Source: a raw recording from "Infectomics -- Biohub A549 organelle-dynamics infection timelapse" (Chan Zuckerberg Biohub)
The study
Live A549 human lung adenocarcinoma cells carrying fluorescent reporters are filmed on Mantis, a correlative label-free and light-sheet microscope, with or without virus. With this marker the archive holds 45 dengue fields (MOI 5, five wells) and 9 uninfected fields (one well).

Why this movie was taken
It is one of the dengue fields (MOI 5) in a collection made to follow cell organisation over time during infection; it was not chosen for what it shows. Left panel: fluorescence, green = G3BP1 (cytosolic; gathers in stress granules), magenta = pAL40 (viral infection reporter). From general knowledge, not the record, such flavivirus sensors are anchored in the endoplasmic reticulum and move into the nucleus once cut by the viral protease. Right panel: label-free phase of the same field, one plane. 67 frames, 30 min apart, from 5 h to 38 h after infection, taking the archive's 'hours post perturbation' as the first frame; 0.227 µm per pixel. Fluorescence is a projection that may not span the cells' whole depth, with fixed contrast and gamma 0.7; the brightest parts can saturate. Bleaching, drift and focus are uncorrected. Fields of one well can overlap.

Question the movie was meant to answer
Do the distributions of G3BP1 and the infection reporter, and the cells' shape and number, change over this period after dengue virus is added, and if so when and in which cells?

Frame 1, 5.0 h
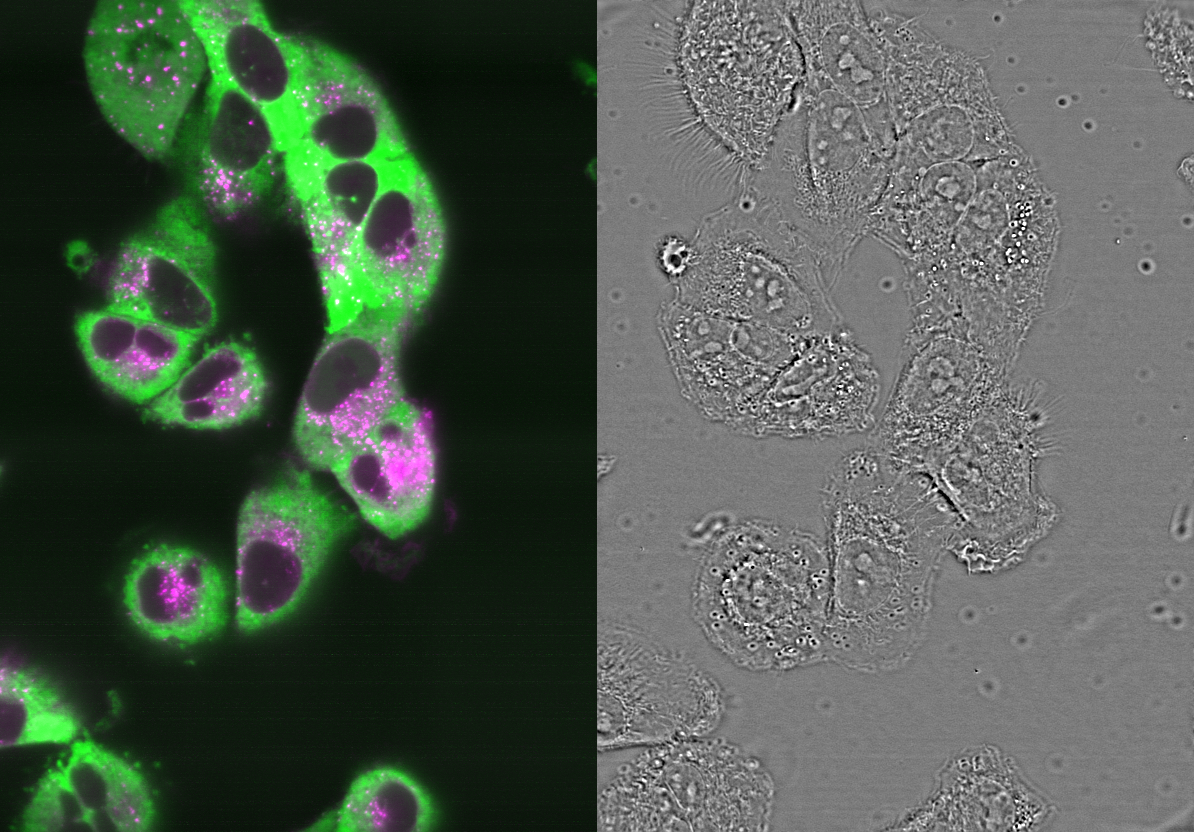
These A549 lung epithelial cells carry two readouts of infection. G3BP1 is an RNA-binding protein that normally stays dispersed in the cytosol. When translation initiation stalls, it condenses with untranslated mRNA into stress granules; in other work, flaviviruses often restrain that response. Dengue copies its RNA on remodelled ER membranes, and its protease cuts viral and some host proteins there. In a related sensor, cleavage frees an ER-anchored fluorescent protein to enter the nucleus (PMC9640912); if pAL40 works likewise, nuclear signal would report active viral protease rather than mere virus entry.

At 5 h, neither response is evident. G3BP1 fills the cytoplasm smoothly and is excluded from interphase nuclei, with no clear granules; its level varies between neighbours, probably through uneven expression. Nuclei hold only faint reporter. pAL40 marks nuclear rims and a dim cytoplasmic network, as expected of ER anchoring, but its brightest pool is perinuclear puncta, densest in one cell of the central group. Some reporter has probably aggregated or reached Golgi or lysosomes, though no marker settles this.

The cells are attached in small islands; several have paired or lobed nuclei. One cell at the island's upper edge has no nuclear void, mixes G3BP1 through its interior and hangs on many fine retraction fibres, so it is probably in mitosis. Infection may be too early to detect, or absent in some cells.

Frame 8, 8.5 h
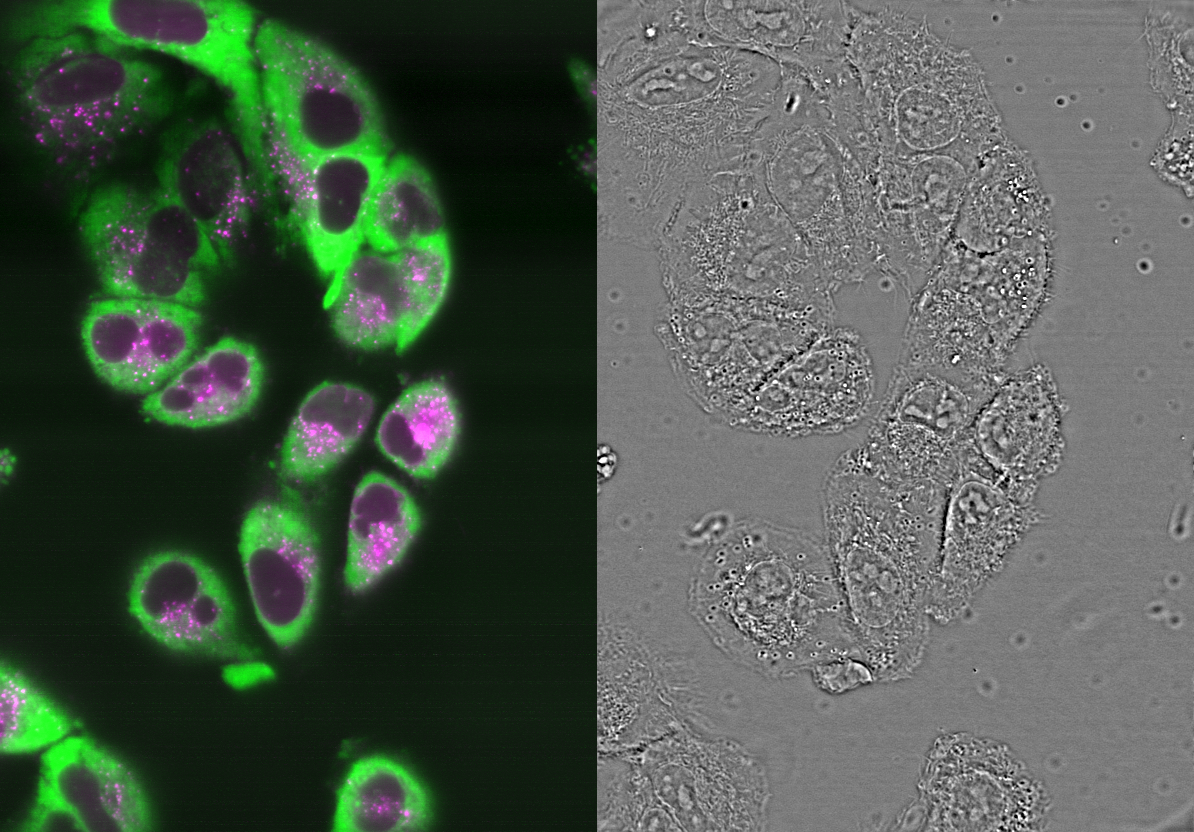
The cells are still cycling, with at most the first hint that infection has taken hold. The reporter-rich cell rounds up by 7.5 h, when G3BP1 enters its nuclear region, and is two cells by 8.0 h; a neighbour on the island's outer edge, already rounded at 7.0 h, divides at the same time. Nuclear-envelope breakdown in mitosis would explain the brief loss of G3BP1 exclusion. The cell between them is in mitosis at 6.5 h and is two smaller cells by 7.0 h. The cell with retraction fibres had split by 5.5 h, and its daughters then spread.

Both daughters of the reporter-rich cell inherit pAL40 puncta. Some daughter nuclei keep a faint haze, probably contents trapped or exchanged as the envelope reformed, so weak nuclear signal after division is poor evidence of viral protease. One interphase nucleus at the island's top edge is harder to dismiss: its reporter rises by about 40% between 7.5 and 8.5 h while its G3BP1 does not, possibly the earliest cleavage. G3BP1 stays diffuse, without evident stress granules.

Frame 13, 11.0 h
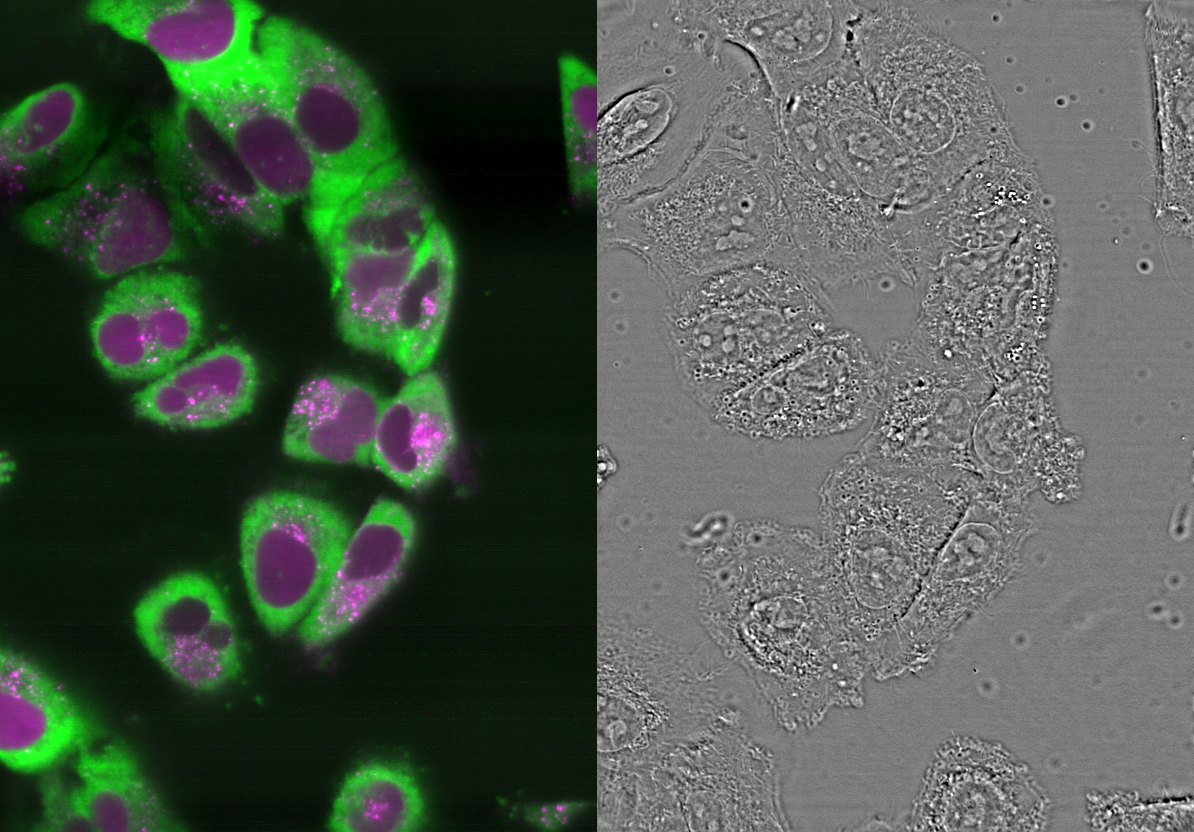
Many cells now appear to be making active viral protease: pAL40 is gathering in their nuclei. The cell at the island's top edge leads, its nuclear reporter climbing steadily from 8.5 h and roughly doubling by 10.5 h. In most others the rise is slight at 9.5 h and clear from 10.0 to 11.0 h, including the large cell near the lower-left margin. It also fills nuclei of the paired-nucleus cells and other interphase cells that were dark at 8.5 h and did not divide in between, so trapping at mitosis cannot explain it. Cleavage of ER-held reporter, followed by import, probably does; uninfected cells of the same experiment show no such filling. The puncta persist, so they may be a pool the protease cannot reach.

The response is uneven. The lowest cell of the central chain and several cells on the outer edge keep darker nuclei, which argues against a uniform brightness shift and suggests later or weaker infection.

G3BP1 remains diffuse, without stress granules; its bright crescent below the chain at 10.0 h matches a ruffling cell margin, gone by 11.0 h. The cells stay attached and motile.

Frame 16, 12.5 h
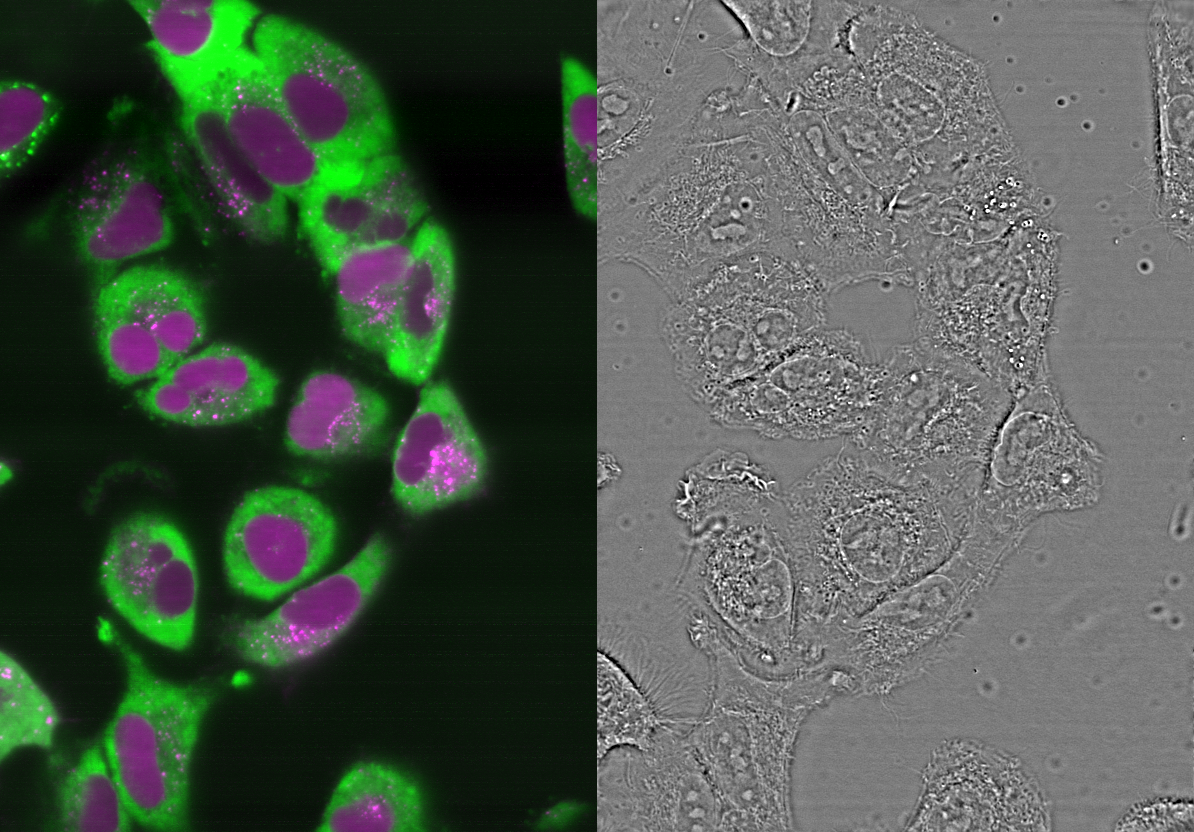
One infected cell now mounts the first clear stress response: in the cell at the upper-left edge, G3BP1 condenses into bright cytoplasmic granules at 12.5 h, absent at 12.0 h. Stalled translation initiation, perhaps after viral double-stranded RNA activates the kinase PKR, would explain assembly within 30 min. Its nucleus already held reporter, but equally positive neighbours keep G3BP1 diffuse, so protease activity alone does not predict granules.

Nuclear pAL40 keeps rising, including in the lowest chain cell and others that lagged at 11.0 h, consistent with staggered infection. In the cell just inside the reporter-rich cell's outer daughter, itself born from the 6.5 h division, and in the large cell below it, puncta thin out as the nuclei brighten. Some of that pool may be cleaved, but uninfected cells of this experiment also lose puncta over these hours without filling their nuclei, so turnover or bleaching could be enough.

Infection has not stopped division. The strongly positive lower-left cell has lost its nuclear boundary, mixes G3BP1 with reporter and trails retraction fibres, as in mitotic rounding. Other cells still ruffle and migrate.

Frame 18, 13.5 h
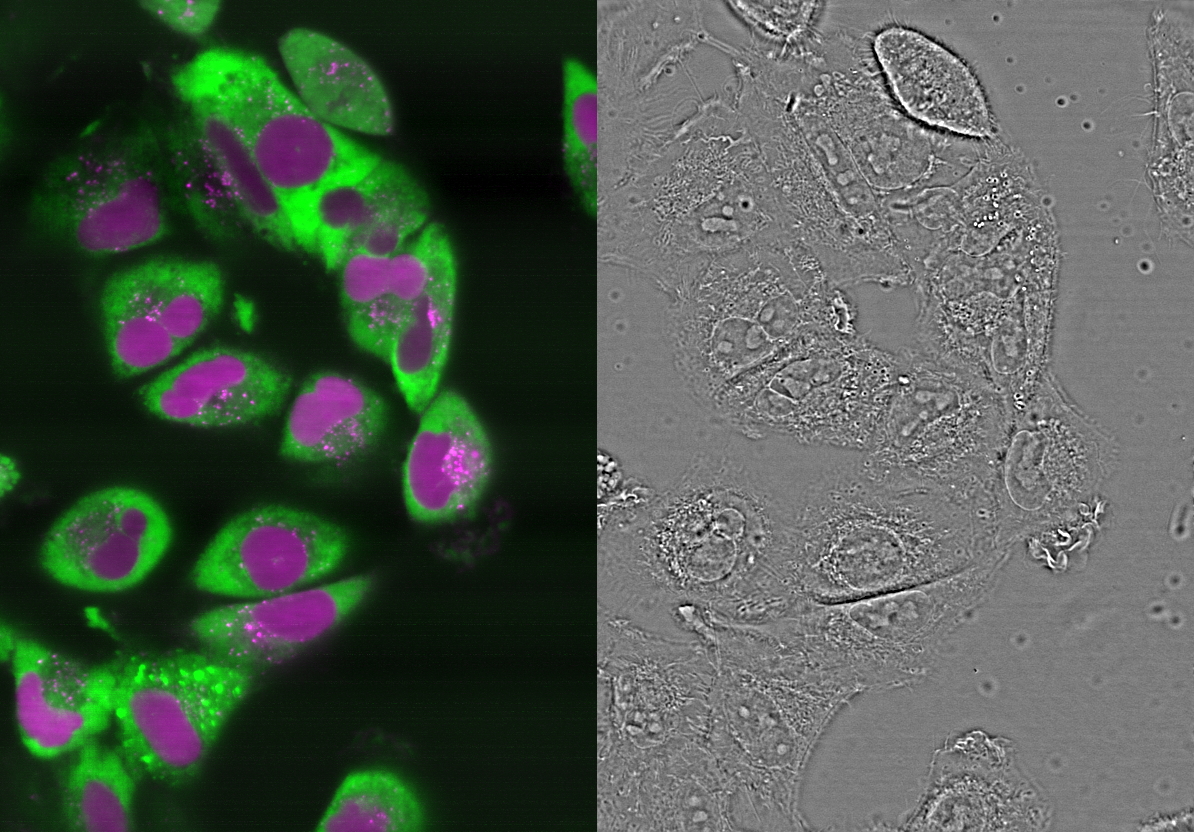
A second infected cell now mounts a stress response. Next to the newly divided lower-left cell, G3BP1 leaves its diffuse pool and condenses into many large cytoplasmic granules at 13.5 h, having shown none clearly at 13.0 h. The cell stays spread, so this looks like regulated stalling of translation, possibly through PKR, rather than collapse. Its nucleus already held reporter, and most equally positive neighbours remain granule-free, so the trigger is probably a local threshold in viral RNA sensing. The first granule-bearing cell leaves the field after 13.0 h, so whether its granules persist is unknown.

The lower-left cell did complete mitosis: by 13.0 h a daughter has a re-formed nucleus, and by 13.5 h it is spreading with strong nuclear pAL40. The large, reporter-positive cell at the island's top edge now rounds up, losing its nuclear boundary within 30 min. Beside it, the cell whose nucleus filled with pAL40 earliest also appears to enter mitosis, its reporter and G3BP1 mixing at 13.5 h. Infected cells thus still enter and finish division.

The reporter-rich cell's right daughter ruffles outward as its nucleus brightens, consistent with later protease activity.

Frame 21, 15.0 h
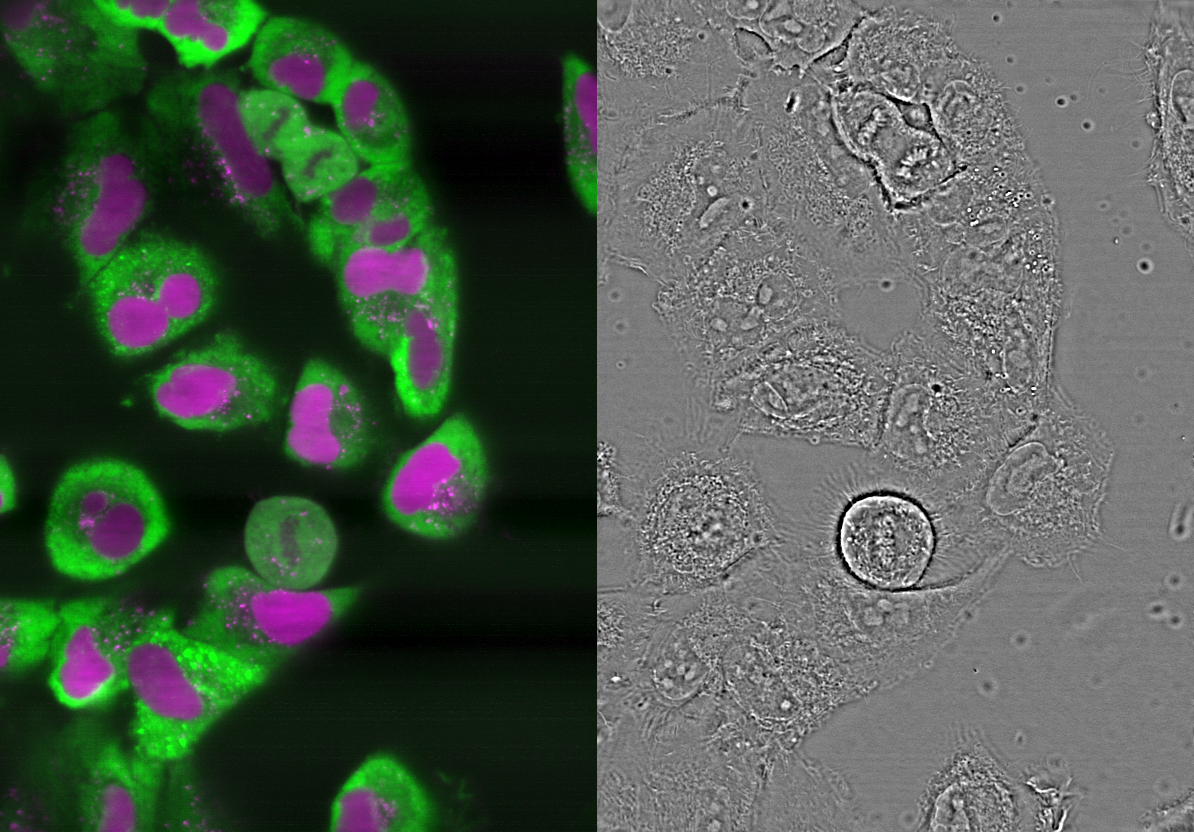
Infection still does not block mitosis: the rounded cell at the island's top edge divides at 14.0 h, blebbing as its daughters separate, and both nuclei hold pAL40 again by 14.5 h. Such fast refilling fits re-import of an already cleaved, soluble reporter, so it need not mean new protease activity. Two more reporter-positive cells follow. In the large G3BP1-bright neighbour and the cell above the spindle-shaped one, nuclear pAL40 dims by 14.5 h while G3BP1 is still largely excluded, perhaps because the reporter leaks out in late prophase. By 15.0 h the first has separating chromosome plates and the second a metaphase plate.

Stress granules persist for at least 1.5 h in the lower-left cell, but by 15.0 h they look finer and diffuse G3BP1 is higher, suggesting partial disassembly. At 15.0 h the upper paired-nucleus cell of the central chain also gains many fine G3BP1 puncta, absent at 14.5 h and much smaller than the lower-left cell's granules. Most other neighbours remain granule-free.

In the reporter-rich cell's right daughter, puncta thin out as the nucleus brightens; because uninfected cells lose puncta too, this alone does not show cleavage of that pool.

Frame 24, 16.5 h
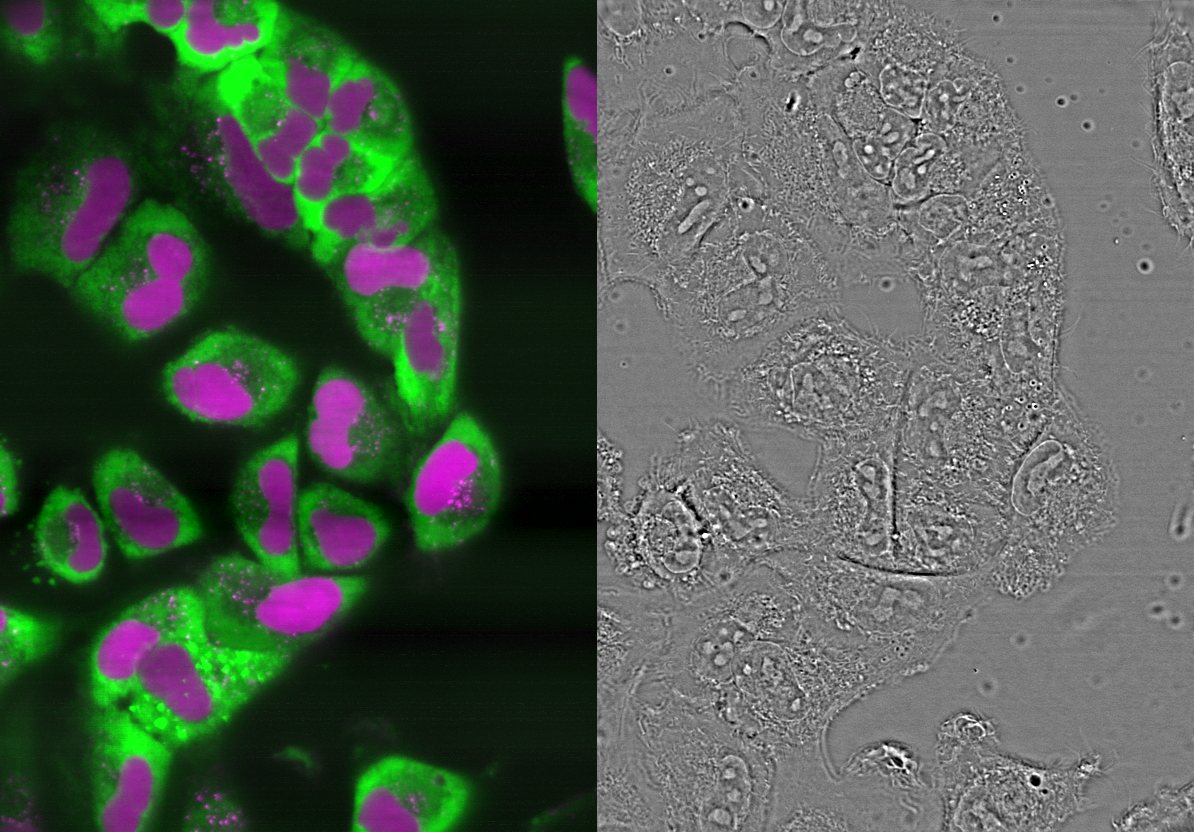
The stress response in the lower-left cell is sustained rather than resolving. Its G3BP1 granules, finer at 15.0 h, are larger and fewer from 15.5 h, so the partial disassembly I suggested was brief at most. Small condensates probably fuse or exchange material while translation stays limited; a cycle of dissolving and re-forming, described in other virus-infected cells, is also possible. Its nuclear pAL40 is lower than in the adjoining cells, whose G3BP1 remains largely diffuse, so granules again do not track reporter level.

Infected cells keep dividing. Both cells in mitosis at 15.0 h have two daughters by 15.5 h, with pAL40 already back in re-formed nuclei. The G3BP1-bright cell with unequal nuclear lobes rounds up at 15.5 h and has divided by 16.0 h. Its outer daughter sheds or extends small G3BP1-containing blebs and contracts again by 16.5 h, while its sister spreads. Delayed spreading could explain this, as could early injury; its intact nucleus gives no clear sign of death yet.

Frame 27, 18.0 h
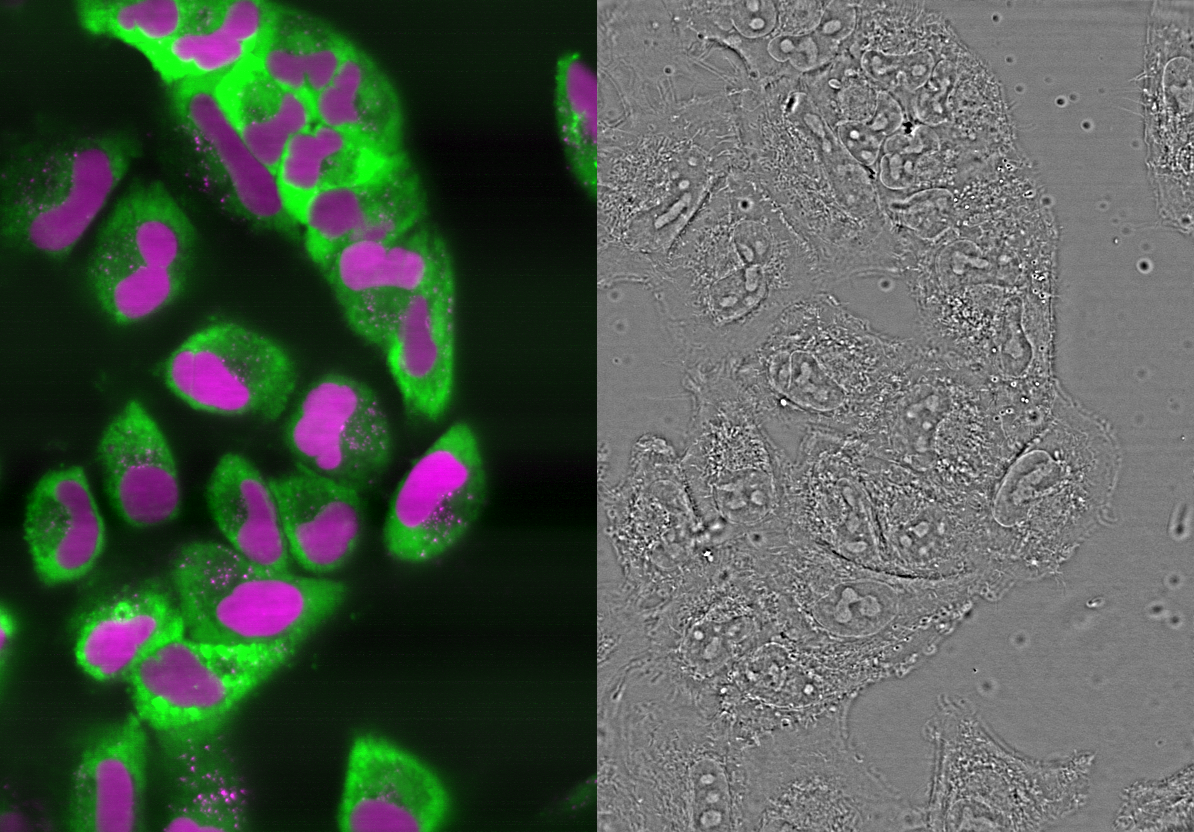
The stress response continues in the lower-left cell and is spreading to others. The first cell still holds G3BP1 condensates about 4.5 h after they appeared, now crowded into a few coarse masses beside the nucleus and under the margin, so translation probably remains restrained. Its left neighbour is largely diffuse at 17.5 h, but by 18.0 h it has contracted and shows bright peripheral clumps and a G3BP1 ring above its nucleus. The ring may be protein packed around a vacuole or a hollow condensate. Contraction alone would brighten the cytoplasm, so this is only a likely onset. This nucleus holds more pAL40 than the first cell's, again separating granules from reporter level. At the far edge of the field, a reporter-positive cell with diffuse G3BP1 at 17.0 h gains small bright foci at 17.5 h and brighter ones beside its nucleus at 18.0 h while staying spread, a clearer new onset.

The blebbing outer daughter recovers: it ruffles at 17.0 h, then spreads with a smoother margin, favouring delayed spreading over the early injury I considered.

No cell clearly enters mitosis here, after several recent divisions. Nuclear pAL40 is broadly steady, with cleavage and loss perhaps near balance.

